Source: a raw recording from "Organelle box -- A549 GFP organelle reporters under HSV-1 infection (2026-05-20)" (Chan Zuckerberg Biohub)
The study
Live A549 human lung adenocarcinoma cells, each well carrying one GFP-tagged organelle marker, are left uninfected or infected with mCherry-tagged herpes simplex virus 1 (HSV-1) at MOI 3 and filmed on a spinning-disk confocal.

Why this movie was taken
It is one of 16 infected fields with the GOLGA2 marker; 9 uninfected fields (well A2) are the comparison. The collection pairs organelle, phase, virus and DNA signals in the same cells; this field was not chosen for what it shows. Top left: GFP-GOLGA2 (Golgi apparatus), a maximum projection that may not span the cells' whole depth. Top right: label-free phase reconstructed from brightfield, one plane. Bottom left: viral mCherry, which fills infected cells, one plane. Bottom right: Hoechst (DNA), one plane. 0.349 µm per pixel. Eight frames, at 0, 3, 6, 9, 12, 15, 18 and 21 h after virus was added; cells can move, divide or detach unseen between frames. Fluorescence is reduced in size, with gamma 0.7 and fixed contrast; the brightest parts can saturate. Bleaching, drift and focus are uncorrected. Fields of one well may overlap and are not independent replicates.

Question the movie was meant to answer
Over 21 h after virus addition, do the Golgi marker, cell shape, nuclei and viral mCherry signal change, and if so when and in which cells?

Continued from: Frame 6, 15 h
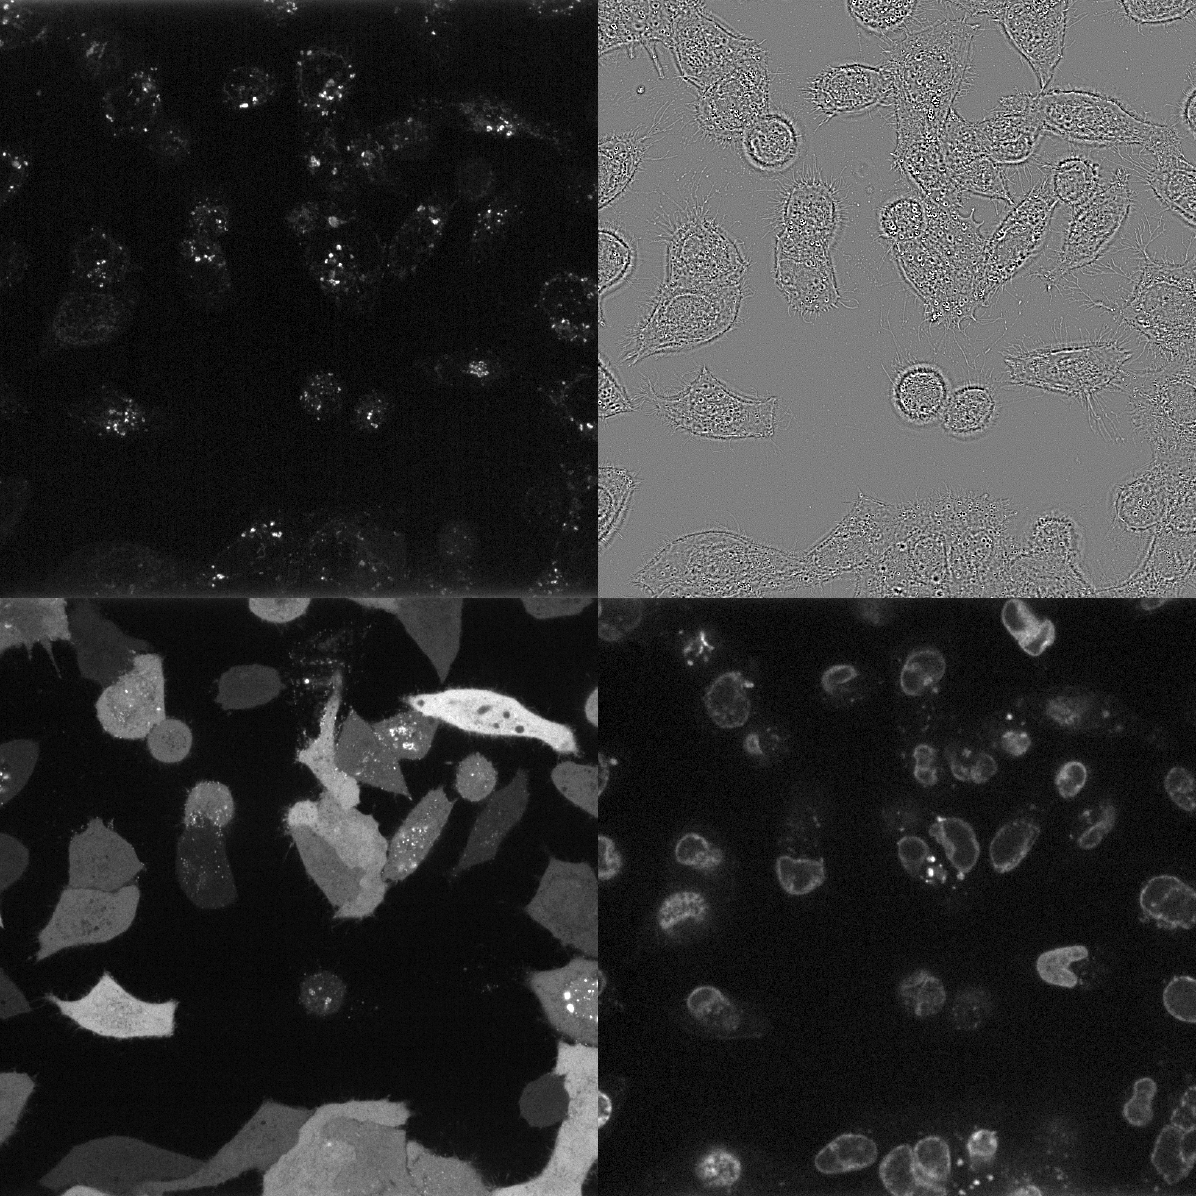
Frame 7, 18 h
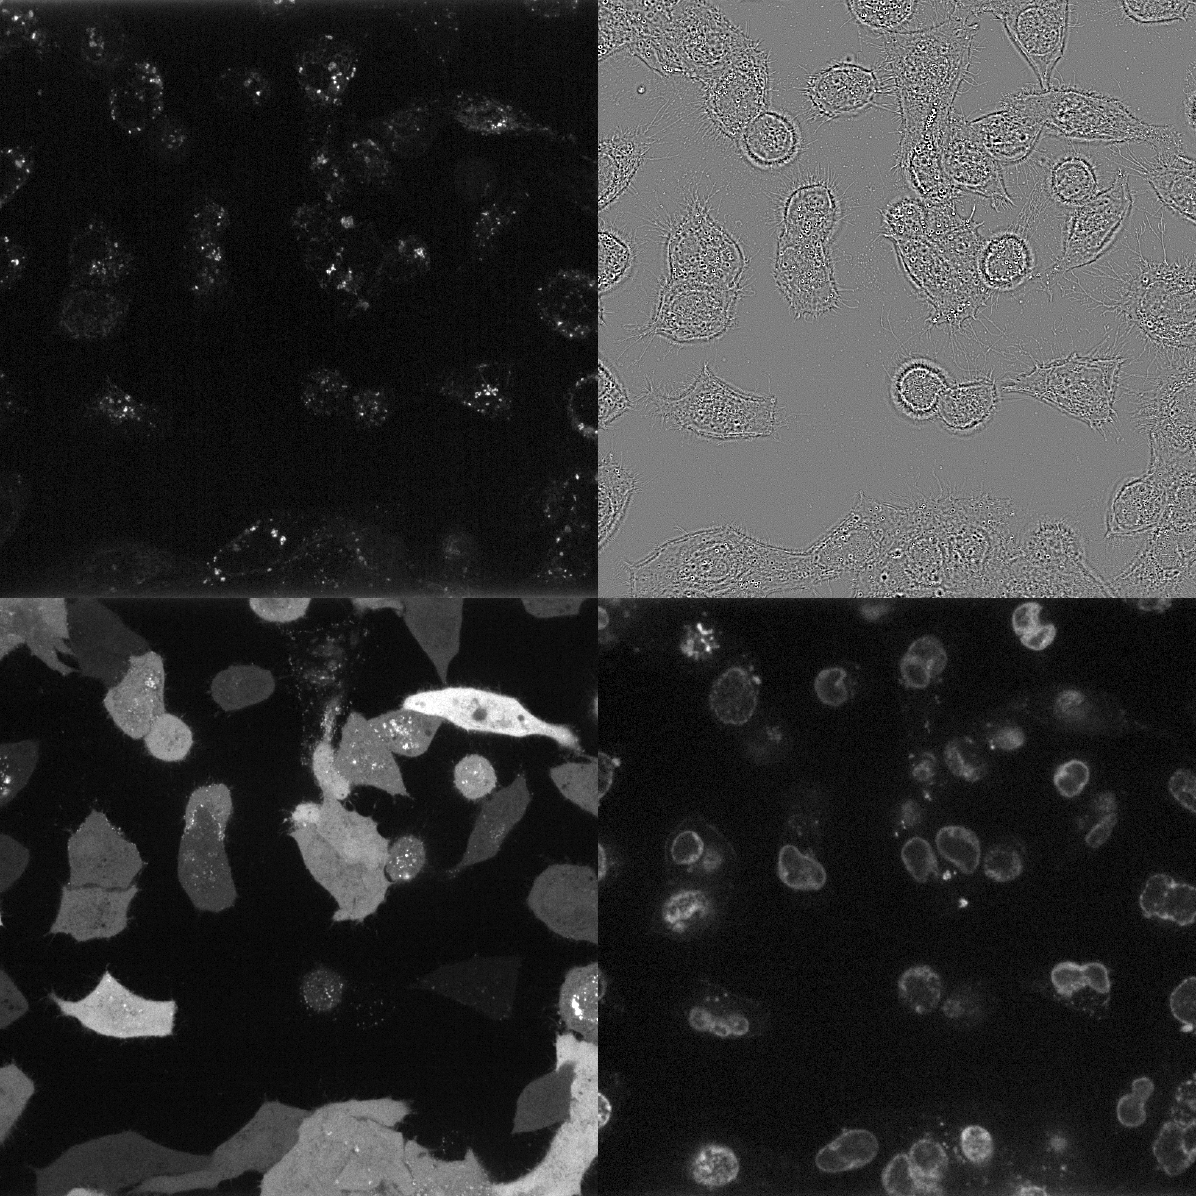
One of the last holdouts is now entering viral gene expression. The horseshoe-nucleus cell gains faint diffuse mCherry as its nucleus becomes two rimmed lobes and its compact GOLGA2 cluster loosens into separate puncta. It had kept its cluster through earlier retraction and now spreads again, so infection explains this dispersal better than contraction does. The small partner cell in the gap still lacks clear diffuse mCherry.

mCherry is becoming more even between unequal neighbours in the central bright cluster and the bottom group. Cell fusion, which some HSV-1 strains cause, could mix their cytoplasm, but the brighter cells have not lost signal while their neighbours gained, as dilution into a partner would predict unless their own synthesis made up the loss. The left-hand pair has reached similar levels while a dark cleft still separates its cells, so independent catch-up expression is enough to even out neighbours.

The elongated positive cell rounds up. Beside the tall cell, a bright process withers while mCherry puncta and a weak haze build up in the tall cell without evenly filling its outline; this fits shed material, uptake or very weak expression. The spindle cell's vacuole-like spaces rearrange rather than uniformly enlarge.

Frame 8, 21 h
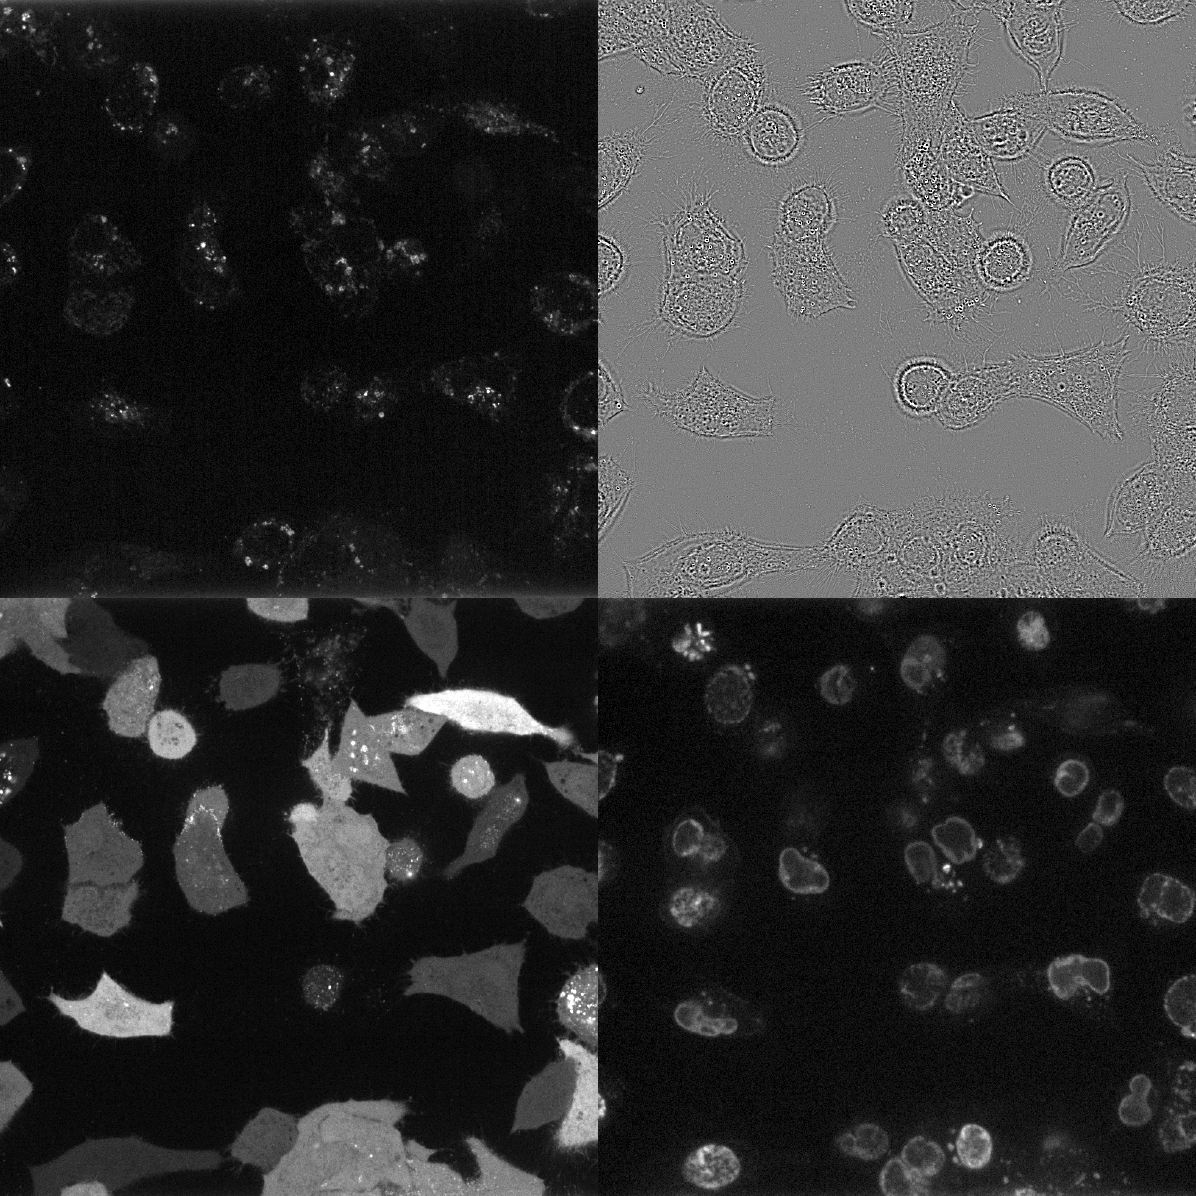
Viral expression now accelerates in the late horseshoe-nucleus cell: diffuse mCherry climbs about sixfold within 3 h, from barely detectable to moderate. Its GOLGA2 puncta scatter farther, and its rimmed nucleus broadens. The cell spreads rather than contracts, so Golgi dispersal here does not need rounding. Its small gap partner also flattens but still lacks clear diffuse mCherry. The tall cell has puncta and a weak, patchy haze, but no even fill.

Fusion now looks less likely. Thin dark borders still separate cells of the bottom group, and one of them rounds and stays dimmer than its bright neighbour, so its cytoplasm has not mixed. The central pair looks evenly filled, but its brighter member has kept its signal while the other caught up, and their nuclei remain apart.

In the pair left of centre, mCherry puncta sharpen into a beaded line along the cell border. Reporter-containing membrane folds or vesicles are possible; HSV-1 is known to spread across junctions, but mCherry alone cannot identify virions.

The spindle cell's large vacuole-like spaces mostly disappear from this plane, weakening the idea of steady vacuolation. Most cells remain attached and retain mCherry, so widespread lysis is not evident by 21 h.

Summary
HSV-1 takes over these A549 cells in staggered fashion. At 0 h, cells are spread, nuclei are textured, and many cells have one compact GOLGA2 cluster beside the nucleus. By 3 h, about ten cells have rounded, and two of these carry the first trace of mCherry. By 6 h, about twenty cells express it, half of them weakly; several have DNA pushed to a nuclear rim, and GOLGA2 is breaking into puncta. From other work, the rim probably reflects viral replication compartments displacing host chromatin [PMC5378911], while the Golgi supplies membranes for virus assembly.

Between 9 and 15 h, mCherry appears in most remaining cells and compact GOLGA2 clusters become rare. Where the order can be followed in late cells, the nucleus may change first: the tall upper cell and the lower stacked cell have hollow nuclei before their GOLGA2 disperses. The horseshoe-nucleus cell keeps its cluster until 15 h, then loses it at 18–21 h as mCherry rises and the cell spreads. Cell shape changes in both directions, and some contracted cells re-extend without regaining a compact Golgi. At 21 h, most cells remain attached and mCherry-positive, with scattered, generally dimmer GOLGA2.

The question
Largely answered. All four features change here: shape from 3 h; mCherry as a trace at 3 h and clearly at 6 h; nuclei by 6 h; GOLGA2 possibly at 3 h in rounded cells, clearly by 6 h, and broadly by 9–15 h. The share of bright GOLGA2 area held in large clusters falls from 96% at 0 h to 79% at 6 h, 56% at 9 h and 27% at 21 h. In three uninfected fields it stays at 91–99%, GOLGA2 keeps nearly all its brightness, nuclei stay textured, and cells divide and close their gaps, with no mCherry. Bleaching therefore does not explain the GOLGA2 loss. A second infected field shows the same Golgi breakdown. mCherry reaches most cells, but the small gap partner never gains clear diffuse signal and the tall upper cell gains only puncta and weak haze. Limits remain: one well per condition, a reporter that can lag infection, 3 h sampling that blurs order, and single planes that can hide rounded nuclei.

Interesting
1. The tall upper cell has a hollow nucleus by 9 h and scattered GOLGA2 by 15 h, without mCherry evenly filling it. It may be infected with a weak or delayed reporter; its mCherry puncta could be taken-up material. Moderately confident. Staining for ICP4 and ICP8 after imaging would test this.

2. The horseshoe-nucleus cell turns positive only at 18 h, about 12 h after the first clearly positive cells. Onsets spread over more than 3 h are known within one HSV-1 infection of Vero cells [PMC5671993], but this is much later. It may have been infected later by virus from neighbours, or held an incoming genome in check. The delay is clear, its cause unknown. Neutralising antibody added after entry should prevent secondary cell-free infection, though not all cell-to-cell spread; genome labelling could reveal early entry.

3. The central bright neighbours differ in mCherry at 12–15 h but are nearly uniform by 21 h. Catch-up expression is the simpler reading: the brighter cell never loses signal, and the left-hand pair evens out across a visible cleft. Local fusion is not excluded, because continuing synthesis could hide a loss. A membrane marker, mixing of two cytoplasmic dyes, or photobleaching one side and watching for recovery from the other could decide.

